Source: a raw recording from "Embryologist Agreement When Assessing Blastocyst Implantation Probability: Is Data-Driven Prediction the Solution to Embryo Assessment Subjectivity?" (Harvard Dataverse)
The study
Embryologists and a data-driven model graded videos of human IVF embryos for implantation probability, to examine how far assessors agree. There are no treatment or control groups; this embryo's grades and outcome are not given.

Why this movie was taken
It is one recording of the collection, not chosen for what it shows, and may be uneventful. It shows one living human embryo in a round microwell of a time-lapse incubator (EmbryoScope-type, inferred). Grey is label-free transmitted light at one focal plane; there are no markers. The large ring is the well wall. 567 frames, about 15 min apart, run from 0.2 to 141.6 h on the instrument's clock (zero not stated; inferred: insemination). Frame 100 = 24.9 h, 200 = 49.9 h, 300 = 74.9 h, 400 = 99.8 h, 500 = 124.9 h. No stimulus is recorded; insemination method and culture conditions are unknown. Pixel size is not recorded. Limits: resampled from 756 source frames, with repeats; compressed, shrunk, not registered; corner labels blanked. Frames 269-283 are very dark (inferred: illumination fault). Abrupt whole-field shifts in position, focus or brightness are probably instrumental.

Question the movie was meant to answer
What visible changes does this embryo undergo during culture, and when, that an assessor could use to grade it?

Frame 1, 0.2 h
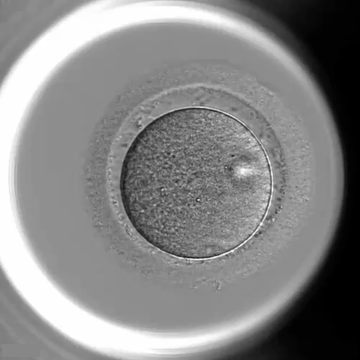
This is a single human egg, just inseminated if the clock's zero is insemination, still enclosed in its zona pellucida, the glycoprotein coat that will hold the dividing cells together. The cytoplasm already holds the mitochondria, stored mRNA and proteins that normally run the first two to three days, until the embryo's own genome takes over. Known from other embryos: sperm entry triggers calcium oscillations, the egg completes meiosis and extrudes a second polar body, two pronuclei form and fade, and cleavage leads to compaction and a blastocyst. The recording asks which of these steps this embryo completes, and when, because timing and regularity are what assessors grade.

At present the cell is undivided, with a smooth, taut membrane and evenly granular cytoplasm carrying only a few small refractile inclusions. No pronuclei are visible, as expected this early, and I cannot identify a polar body with confidence. The perivitelline space is wide, especially on one side, and contains granular material. No cumulus cells remain around the zona, so the egg was stripped, which fits ICSI but does not prove it. The bright patch near one edge of the cytoplasm could be an out-of-focus polar body, a vacuole or a local surface dent, perhaps from injection; later frames may decide.

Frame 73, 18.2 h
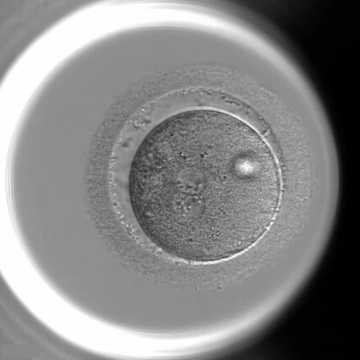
The egg has been fertilised and is now a zygote: two pronuclei lie against each other, one probably maternal and one paternal. Their nucleolar precursor bodies cluster along the shared border, a polarised arrangement many assessors regard as favourable. From about 4 h the cortex facing the wide perivitelline space is locally dark, and a rounded, blurred body lies there from about 10 to 14 h; it could be the second polar body out of focus or reorganising cortex, and I cannot decide. Deeper in, bright granules gather from about 8 to 10 h, and by about 12 h they form two clusters of precursor bodies. Both pronuclear outlines are clear by about 16 h, and by 18 h they lie closer to the centre. In one time-lapse series pronuclei appeared at about 9 h on average [PMC6955590], so this is unremarkable. In human zygotes, sperm-centrosome microtubules and dynein draw pronuclei together and inward, probably the mechanism here, while DNA replicates.

Two pronuclei imply that meiosis finished, though I cannot identify the second polar body with confidence. The cell keeps its diameter within a few per cent. The bright patch persists for 18 h in nearly the same place, which argues against a transient injection dent; a vacuole or an out-of-focus polar body remains possible.

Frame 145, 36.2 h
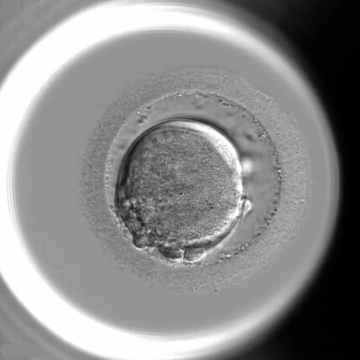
The zygote has completed its first mitosis and is now most probably a two-cell embryo with cytoplasmic fragments. Its pronuclei stay together, with precursor bodies along their border, until 25.2 h, are faint by 25.7 h and are gone by 25.9 h, as their envelopes break down and the parental chromosomes enter mitosis. The cell is still round at 27.7 h, furrowed all round by 27.9 h and two overlapping blastomeres by 28.2 h, so the furrow closes in about half an hour. About 2.3 h from fading to cleavage is ordinary; a human series reports about 2.6 to 3.1 h [PMC11989818].

The new cleavage surface is ruffled from the moment it forms, and by about 30 h small blebs from that region cluster beside the blastomeres, where they remain at 36.2 h. They are probably cytoplasm pinched off by an unstable cortex during division; graders would count this fragmentation against the embryo. Between about 31 and 34 h the blastomeres roll over each other until one largely covers the other. The single clear outline is about four-fifths of the zygote's diameter, as expected for half its volume, so this is stacking rather than reversed cleavage, and equality is hard to judge.

The bright patch stays put as the cell moves off it, which rules out the vacuole suggested earlier; it lies outside the cytoplasm, perhaps a polar body or a well feature.

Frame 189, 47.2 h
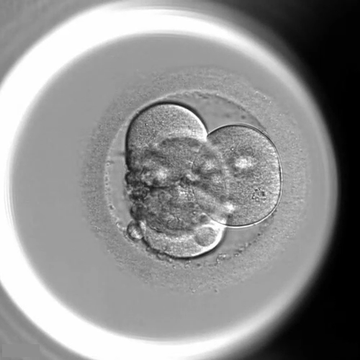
Both blastomeres have now completed their second mitosis, making this a four-cell embryo. The two blastomeres remain stacked to 38.7 h, when the deeper one is already indented; by 39.0 h it is two cells beneath a large undivided one, which itself divides between 40.5 and 41.0 h. That confirms stacking rather than reversed cleavage. The two-cell stage lasted about 11 h for one blastomere and nearly 13 h for the other, compatible with full cell cycles, and the two divisions were just under 2 h apart, a modest asynchrony.

Four outlines of broadly similar size, one of them deep behind another, can be made out at 41.5 to 43 h, before the cells shift. No further division is evident to 47.2 h. The blastomeres instead move against each other, three with clear outlines and the fourth blurred and overlapping them at the centre, perhaps in the tetrahedral packing typical of this stage. Fragments persist along one side and between cells. Overlap makes equality hard to judge.

The smooth disc in one blastomere from 43.4 h could be a nucleus, a vacuole or an overlying fragment. The bright patch keeps its place through these rearrangements, favouring a well feature over a polar body.

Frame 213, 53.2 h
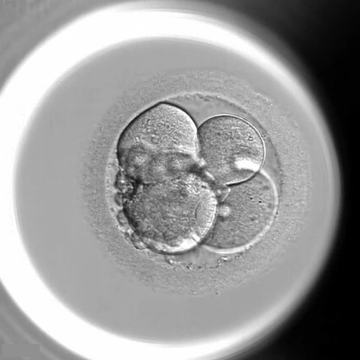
One blastomere has started the third round of cleavage, so the embryo now has five cells: four clear outlines plus the overlapped blastomere of the four-cell stage. This blastomere stays whole and round to 52.4 h and is two cells by 52.7 h, so furrow ingression took a quarter of an hour or so, driven presumably by an actomyosin ring. Just before dividing it measures about 0.64 of the zygote's diameter, close to the 0.63 expected for a quarter of its volume, so this is a third-round division. Dark granules are found in both daughters as each comes into focus, consistent with simple partitioning of cytoplasm. The lower daughter looks larger. Counting from the second cleavages, the cycle lasted about 12 to 14 h, long enough for DNA replication; the others have not visibly followed.

Before this, the blastomeres mainly shifted and flattened together, and one now presses into a point against the zona. Fragments persist. The smooth disc slides to its blastomere's edge and bulges beyond it by 52.2 h, favouring an overlying fragment over a nucleus. The bright patch stays put as the furrow passes, again placing it outside the cytoplasm.

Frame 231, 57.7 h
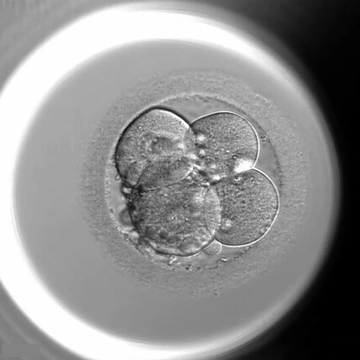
The embryo appears to be in interphase: no blastomere divides in these 4.5 h, and the two newest daughters settle against each other instead. By 53.9 h their overlap has given way to a flat side-by-side contact, and both outlines are sharp by 57.7 h. Cortical tension and weak cell-cell adhesion, within the confining zona, probably drive this. Now that both are in focus, the lower daughter is about a fifth wider than its sister, so it holds perhaps one and a half to two times the volume if both are near-spherical; this division was probably unequal.

The dark central area resolves by 57.7 h into a lens where the margins of two large blastomeres cross. Only four outlines can be traced, but four blastomeres were present at 41 to 43 h and one of them has since divided, so a fifth cell must lie out of focus beneath the others and the fragments.

Fragments persist and shift between the cells, and a small round one becomes distinct beside the lower contact. The rounded patch in the pointed blastomere could be its nucleus or an overlapped fragment.

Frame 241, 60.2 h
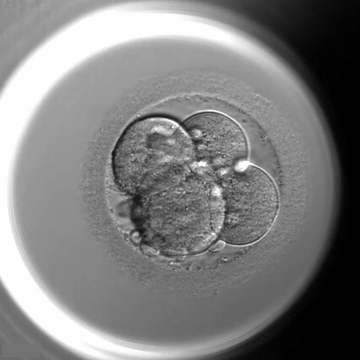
The embryo remains between divisions: no blastomere cleaves in these 2.5 h, and four outlines are traceable, with the fifth cell still hidden. The main change is in the pointed blastomere, which gradually loses its corner against the zona and has a smooth, rounded free surface by 60.2 h. Rising cortical tension could do this, including the actomyosin stiffening that rounds cells for mitosis, but simple release from its neighbours' pressure is equally possible. Only a furrow would decide.

The smaller neighbour slides toward and partly behind it, most clearly after 59.7 h, opening space beside the zona. The lens of overlap with the large lower blastomere blurs late on, probably as their margins shift in depth; this is not evidence of compaction, since the outer cells stay rounded and distinct.

The dark patch in the rounding cell lies closer to its margin as that margin moves, which weakly favours an overlapped fragment over a nucleus. Several peripheral fragments become clearer, more likely through focus or movement than new blebbing.

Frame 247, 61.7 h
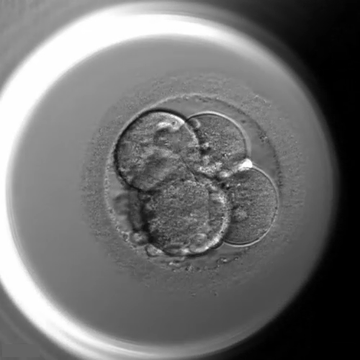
The embryo is still between visible cleavages, but its blastomeres are rounding and sliding apart. The lower large blastomere draws in its broad flank and takes on a smaller, rounder outline, most clearly from 60.9 to 61.4 h. Its formerly pointed neighbour rides up toward the zona, and the cleft between them deepens. Rising cortical tension would loosen their contact this way and could precede mitosis, but neither cell shows a furrow, and rounding alone could be packing or a change in depth.

This separation gives a hint of the hidden fifth cell. The overlap zone stays sharp inside the upper blastomere, its far margin lying beyond the lower cell's now rounded top, and a blurred grey border shows on that cell's outer side. A deeper blastomere would explain both, although fragments could also produce the grey border.

Fragments persist, and the distinct outer cell margins argue against compaction.

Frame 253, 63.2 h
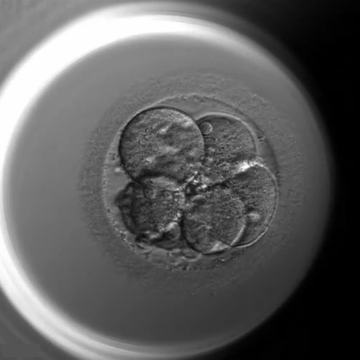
The lower large blastomere has divided, so the embryo now has six cells: five traceable outlines and the blastomere hidden since the 53 h division. It rounds up as its contact with the upper cell loosens, is still spherical at 62.7 h, and by 62.9 h is elongated toward the fragment-rich side with a furrow notching its outer margin. Two daughters are separated by a deep cleft at 63.2 h. This supports mitotic rounding as the cause of the earlier retraction. Anaphase spindle elongation and a contracting actomyosin ring presumably drove this final split, within about half an hour. The daughters look similar in size, but fragments obscure the outer one.

This division belongs to the third round yet trails the first of that round by about 10 h, marked asynchrony among blastomeres that were born within 2 h of each other.

The upper blastomere also becomes nearly circular, without a furrow. Its sharp overlap line disappears by 62.4 h as the cells part. The four outlines visible just before the split add up to only about 60% of the zygote's volume if spherical; fragments account for some of the rest, and the hidden blastomere probably for much of it.

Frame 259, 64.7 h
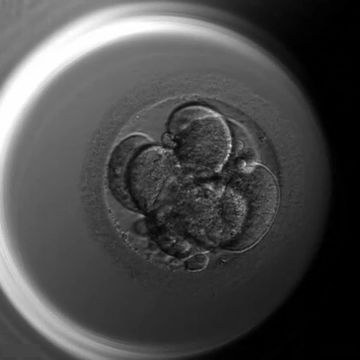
The upper blastomere has divided, so six cells are now in view and seven are expected, one still hidden. It stays single and almost spherical until 63.9 h and is two cells by 64.2 h, so cytokinesis fits within one sampling interval or so. Its rounding before the split was therefore probably mitotic, which the earlier notes left open. This division comes about an hour after that of its lower neighbour, so these two are close to synchronous; the pair born at 53 h shows no furrow.

The daughters then move apart: one settles against the zona and is partly covered by a daughter of the lower cell, while the other moves toward the opposite side. Loss of the round parent probably frees space, letting cortical tension and adhesion repack the cells. Small blebs lie in the cleft between the new daughters by 64.4 h, perhaps pinched off during division, perhaps older fragments exposed.

The reshuffling does not expose the hidden blastomere, which probably lies beneath the fragments. Overlap prevents a firm size comparison, and the still distinct outer margins show no compaction.

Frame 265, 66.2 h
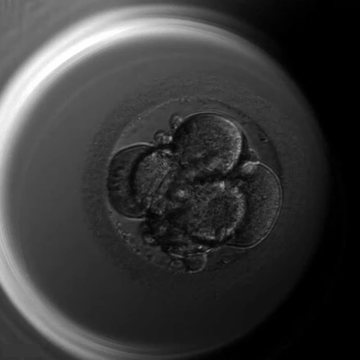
The embryo is repacking after its recent divisions, and no new furrow appears in these 1.5 h. The uppermost blastomere slides along the zona toward the large lateral cell. Its double contour closes gradually, a sloping shoulder forms on its trailing flank by 65.7 h, and by 65.9 h it has a single, broader, rounded margin. Two overlapping blastomeres moving into register would explain this, though one cell relaxing from a tilted shape after division is also possible. Only five outlines are now clear, so the sixth cell counted earlier is probably hidden by overlap rather than lost.

The central blastomere's irregular edge becomes rounder, and the cleft above it sharpens. Cortical tension, still stronger than cell-cell adhesion, would favour such rounded, separate cells; renewed mitotic rounding is possible but unsupported without a furrow. There is still no compaction.

Small fragments become prominent beside the upper cell at 65.9 h, more likely carried out or uncovered by its movement than newly shed.

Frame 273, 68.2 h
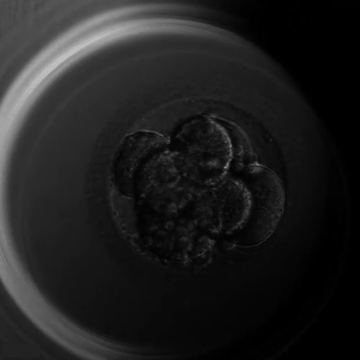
The embryo is still repacking between divisions, and two overlapping blastomeres at the top are sliding out of register again. From 66.4 h a second thin, curved margin emerges behind the upper blastomere, toward the large lateral cell, and it widens into a crescent by 68.2 h as the front cell shifts away. This supports the view that the sixth cell was hidden by overlap, and weakens the alternative that a single tilted daughter had relaxed; six outlines can again be made out.

On the opposite side, the outer blastomere gradually moves up along the zona, leaving fluid-filled space behind it. Cortical tension and weak adhesion probably drive these slow slides, with no furrow visible. The rounded margins and deep notches between outer cells still show no compaction.

The small fragments beside the upper cell are displaced as it moves. The fragment-rich side looks fuller, perhaps because a blastomere lies beneath it, but fading illumination makes this uncertain.

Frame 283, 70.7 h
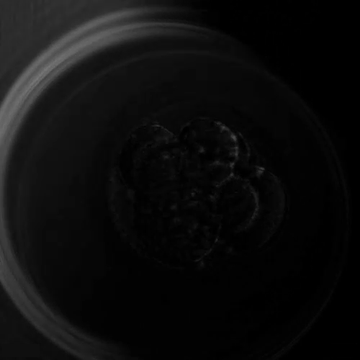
The embryo is still repacking, with no cleavage furrow evident in these 2.5 h, although the failing illumination makes that a weak negative. The front upper blastomere slides back toward the large lateral cell, narrowing the crescent of the cell behind it that had widened by 68.2 h; the two seem to move in and out of register, so this is positional shuffling rather than growth or division. The outer blastomere on the opposite side creeps further along the zona toward the upper cell. The upper and inner lateral blastomeres now meet at a sharper junction, probably through adhesion or a slight change in overlap.

On the fragment-rich side, a smooth convex margin emerges and is clear by 70.7 h. This strengthens the suggestion that a blastomere lies beneath the fragments. Both daughters of the 63 h division can be followed elsewhere, the outer one having become the inner cell on the lateral side, so this is probably the blastomere that has been hidden since before the 53 h division.

Deep notches and separate arcs persist between outer cells, so compaction has not visibly begun. Dimmer cytoplasm reflects the lamp, not cell death.

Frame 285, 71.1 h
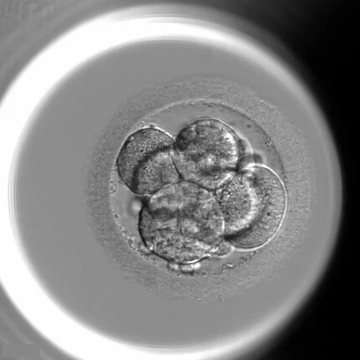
The embryo has survived the dim period apparently unharmed and is still between obvious cleavages: with illumination restored, its blastomeres keep intact, smooth membranes and granular cytoplasm. The sudden detail is the lamp's, so only the two bright frames, about 15 minutes apart, can be compared.

The blastomere on the fragment-rich side now shows a nearly complete dark outline beneath the debris. At about 0.57 of the zygote's diameter it matches the blastomeres that divided at 63 to 64 h and is about a third wider than the daughters of the 63 h division, so it is most likely the fourth blastomere of the four-cell stage, still undivided some 30 h after it formed. From 70.9 to 71.1 h its inner margin becomes rounder and clearer, and the dark band across it shortens. Mitotic rounding could explain this, but so could a slight shift of overlapping cells; there is no convincing furrow.

Broad curved shadows inside both outer lateral regions mark cells overlapping at different depths. Six outlines are clear; with the cell tucked behind the upper blastomere, seven is the best count. Small round fragments sit in the notch beside the upper blastomere, so they may account for part of the crescent I attributed to that hidden cell. Deep notches still argue against compaction.

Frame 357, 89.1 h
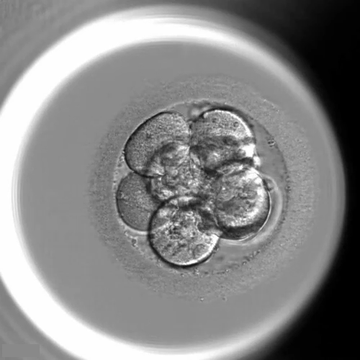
The embryo reaches eight cells but has not compacted by 89.1 h. The large lower blastomere, still whole at 75.1 h, is cleft at 75.4 h and by 75.6 h is replaced by a clearly smaller lower cell, with its sister probably the cell now at the centre. This last member of the four-cell stage thus finishes the third round about 23 h after the first to divide, a pronounced lag. The cells then spread until, by 77 h, seven outlines separate: six around a central blastomere, including deeper cells on both flanks. From about 83.6 to 84.6 h an eighth cell, hidden until then, bulges out between the upper and lateral cells and slips back behind them by 85.4 h, without any division in view.

The two upper blastomeres flatten along a straighter contact from 83.1 h, a possible early gain in adhesion, but the outer notches stay deep, so cortical tension still outweighs it. In other human embryos compaction commonly begins around 80 to 100 h, following major genome activation near the eight-cell stage. This embryo looks slow, though arrest is not established.

The central region turns coarse and irregular by 86.1 h, through overlapping fragments or blebbing. Fewer fragments surround the lower cell, perhaps displaced or reabsorbed.

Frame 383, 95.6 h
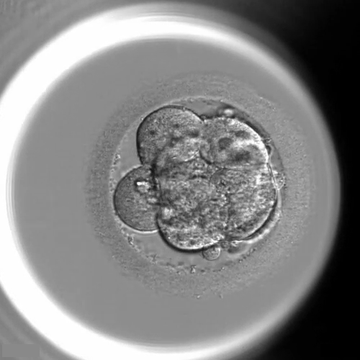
Compaction has begun, though only part of the embryo has joined. To about 92.4 h the blastomeres stay round. By 94.6 h the upper and lateral cells on one side meet along a flatter junction, and the notch between them shallows. The fastest step follows: by 95.6 h the lower and central blastomeres have lost their rounded inner margins and merged visually into one mass with a smoother outer contour. Known from other embryos, actomyosin tension at the cell-fluid surface, with E-cadherin holding the contacts, pulls cells together; that is probably happening here. The earlier concern about arrest weakens, since onset falls within, if late in, the usual range.

Two smooth blastomeres on the opposite side stay rounded with deep notches. They may join later or be excluded, as happens with some abnormal cells. A small disc slides from the lower cell to its outside, so it is a fragment, and remains outside the mass. Obscured boundaries prevent a reliable cell count.

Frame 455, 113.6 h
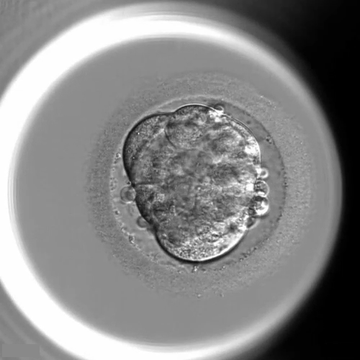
The embryo has become an almost completely compacted morula, after a setback. From 97.0 h several cells stand out as rounded bodies again, so the merging I called the onset of compaction at 95.6 h was not yet stable. Divisions follow at once. The smooth upper blastomere is single at 98.1 h and two cells by 98.6 h, and a cell on the opposite upper side elongates and is cleft at 100.1 h, with two rounded daughters by 100.4 h. The smooth lower outer blastomere is partly covered by a granular cell from 97.4 h, so its division is unclear. Mitotic rounding probably explains much of the loosening.

Compaction then advances quickly, with most boundaries obscured by 101.6 h and the upper cells drawn in by about 103.5 h. One cell rounds out of the lower mass abruptly at 104.1 h and is no longer separate by 107.4 h, as a dividing cell that re-adheres would do. Outright exclusion of the smooth cells now looks less likely: one on the upper flank flattens into a cap by 113.6 h, but may not be fully integrated.

Small round fragments remain outside, several clustered along one flank. Space opens beside the zona there as the mass tightens. No blastocoel is evident, so fluid pumping by an outer epithelium has not visibly begun; embryos that formed blastocysts in one series had compacted by about 90 h and had a full cavity by about 112 h on average [PMC6955590].

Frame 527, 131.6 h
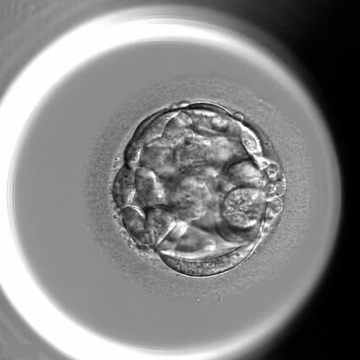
The embryo has become a blastocyst: its outer cells now act as a working trophectoderm enclosing fluid. First the morula reorganises. The upper-flank cap has a sharp inner border at 116.6 h but is no longer distinct by about 118 h, probably integrated or divided. More and smaller outlines from about 125 h suggest further divisions, and a thin bright gap above the flattened lower cell by 125.6 h is probably the first fluid.

Several clear pockets have opened among the cells by 127 h, but between 128.4 and 128.6 h most of them vanish and the embryo shrinks slightly, a small early emptying. Fluid returns within about an hour, and by 131.6 h large clear spaces separate the cells and the periphery has thinned. Known from other embryos, Na⁺/K⁺-ATPase pumps sodium inward and water follows, with tight junctions limiting leakage [PMC3617173]; a leak through young junctions would explain the setback. Fluid pressure probably stretches the wall, which now nearly fills the zona and traps fragments against it; the lower cell bulges into it without clear hatching.

Rounded cells project inward, but no compact inner cell mass is identifiable. Some could be inner-cell-mass precursors or poorly integrated cells. Cavitation is late, but the earlier delay was not arrest.

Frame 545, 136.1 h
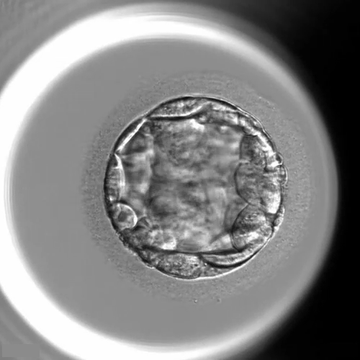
The blastocyst is expanding, and its separate fluid pockets have become one large cavity. Rounded cells crowd the interior until 133.9 h, but by 134.6 to 135.4 h the central space clears and the surrounding cells flatten, and at 136.1 h a thin-walled rim encloses it. The embryo's diameter grows only about 5%, so fluid mostly reshapes the cells while pressure smooths the indented outline; continued ion pumping with sealing tight junctions is the probable cause. Fragments on the thicker flank are squeezed against the zona, with no clear hatching.

One inward-projecting cell is almost spherical at 133.9 h, then broader and blurred by 134.6 h. Mitosis is possible, but so is movement out of focus. The long lower cell appears as two adjoining cells at 136.1 h, suggesting division or a neighbour spreading in.

Three bulky cells persist along one flank. They could belong to the inner cell mass, but remain separate and loosely packed; a compact mass may lie in the blurred granular regions instead. The sparse, uneven trophectoderm would probably lower a grade.

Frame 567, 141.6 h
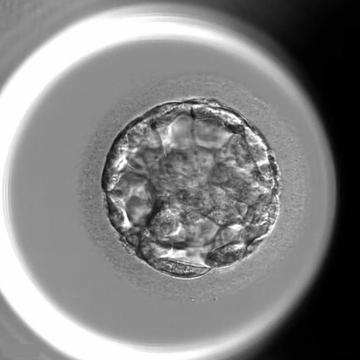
The blastocyst emptied and then pumped itself back up. Its cavity is still open at 137.4 h, with one cell newly rounded inside it, but by 137.6 h the fluid has largely gone, the diameter is down by about a seventh and the cells are crowded together away from much of the zona. Emptying within about 15 minutes suggests a leak through trophectoderm junctions, perhaps opened by pressure, division or contraction. Fragments stay behind against the zona, confirming that they lie outside the epithelium.

Re-expansion is slower. Fluid pockets reappear at the periphery by 138.6 h, and the embryo is back near its former diameter by about 140.8 h, roughly 3 h after emptying, so the barrier has resealed and ion pumping probably continues. The cavity remains divided, and a granular central mass could be inner cell mass or trophectoderm seen face-on.

A notch opens beside the lower cell from about 136.5 h as its neighbour draws inward, and this cell then retracts less than the rest. Its outer margin never passes the position it held at 136.1 h, so adhesion or a failure to retract fits better than hatching. The drop is roughly a third of the volume if the embryo is spherical; some clinics require over half and would call this a contraction [PMC6993169], while others judge by separation from the zona. Pooled cohorts link collapse to lower pregnancy rates [PMC10546075], but recovery here shows viability at the recording's end.

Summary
A human zygote builds a blastocyst inside its zona: it cleaves without growing, its cells adhere, and an outer epithelium pumps in fluid. Precursor bodies of two pronuclei were visible by 12 h, their outlines were clear by 16 h and gone by 26 h, and the first cleavage came at 28 h. Both cells divided, at 39 h and about 41 h, giving four cells, with fragments. Their third-round divisions were spread over 23 h, at 52.6, 63, 64 and 75.4 h. One blastomere lay hidden for much of this time, so fewer cells were visible than present; seven outlines separated by 77 h and an eighth surfaced briefly at 84 h. The cells began merging at 95 h, rounded again from 97 h as some divided, then formed a nearly complete morula by 114 h. Fluid pockets opened by 127 h, closed briefly at 128.6 h, enlarged by 132 h and became one large space by 136 h. The blastocyst emptied at 137.5 h and nearly refilled the zona in about 3 h. Known from other embryos, cortical tension, cadherin adhesion, tight junctions and sodium pumping drive these later steps; none was measured here.

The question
The movie answers this partly. An assessor can use two pronuclei (16 to 25 h), first cleavage (28 h), second-round divisions (39 and 41 h), uneven later cleavage (52.6, 63, 64 and 75.4 h), fragmentation from 28 to 30 h, late and at first reversible compaction (95 to 114 h), late cavitation (127 to 132 h), and emptying with recovery (137 to 141 h). The 57.7, 66.2 and 89.1 h frames show the fragments and uncompacted cells, and 141.6 h shows the refilled blastocyst. In one series, embryos compacted by 94.9 h and fully cavitated by 113.9 h gave more pregnancies [PMC6955590]; this one was slower on both. One focal plane hides cells and leaves cell equality and inner cell mass quality uncertain, and illumination failed around 67 to 71 h. Without this embryo's grade or outcome, the movie cannot show which features predict implantation.

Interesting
1. Cleavage was staggered: the four second-round daughters arose within 2 h, yet divided over a span of 23 h. The cell that divided last was still about as large at 71 to 75 h as its sisters and cousins had been before their own divisions, so it had probably waited some 35 h. This could mean lineages with different cycle lengths, perhaps delayed by DNA damage. The division times are secure; which cell is whose sister is not, and the last cell's identity rests on size and on counting. Multi-plane imaging, then single-cell copy-number sequencing in donated embryos, could test this.

2. Compaction appeared to reverse, as cells merged at 95.6 h were rounded again from 97 h. Two divisions were seen within the next 3.5 h, so mitotic rounding may transiently weaken adhesion. I am moderately sure of the loosening and less sure of its cause. Imaging chromosomes, E-cadherin and myosin live in research embryos would test it.

3. The blastocyst emptied within about 15 minutes and took about 3 h to refill, after a smaller emptying at 128.6 h, suggesting sudden leaks followed by resealing and pumping. Meanwhile one cell stayed near the zona without moving further out, so adhesion is likelier than herniation. The emptying is certain, its mechanism is not. Whether it counts as a collapse depends on the definition used. Fluorescent dextran entry, ouabain treatment and three-dimensional zona imaging could test these.

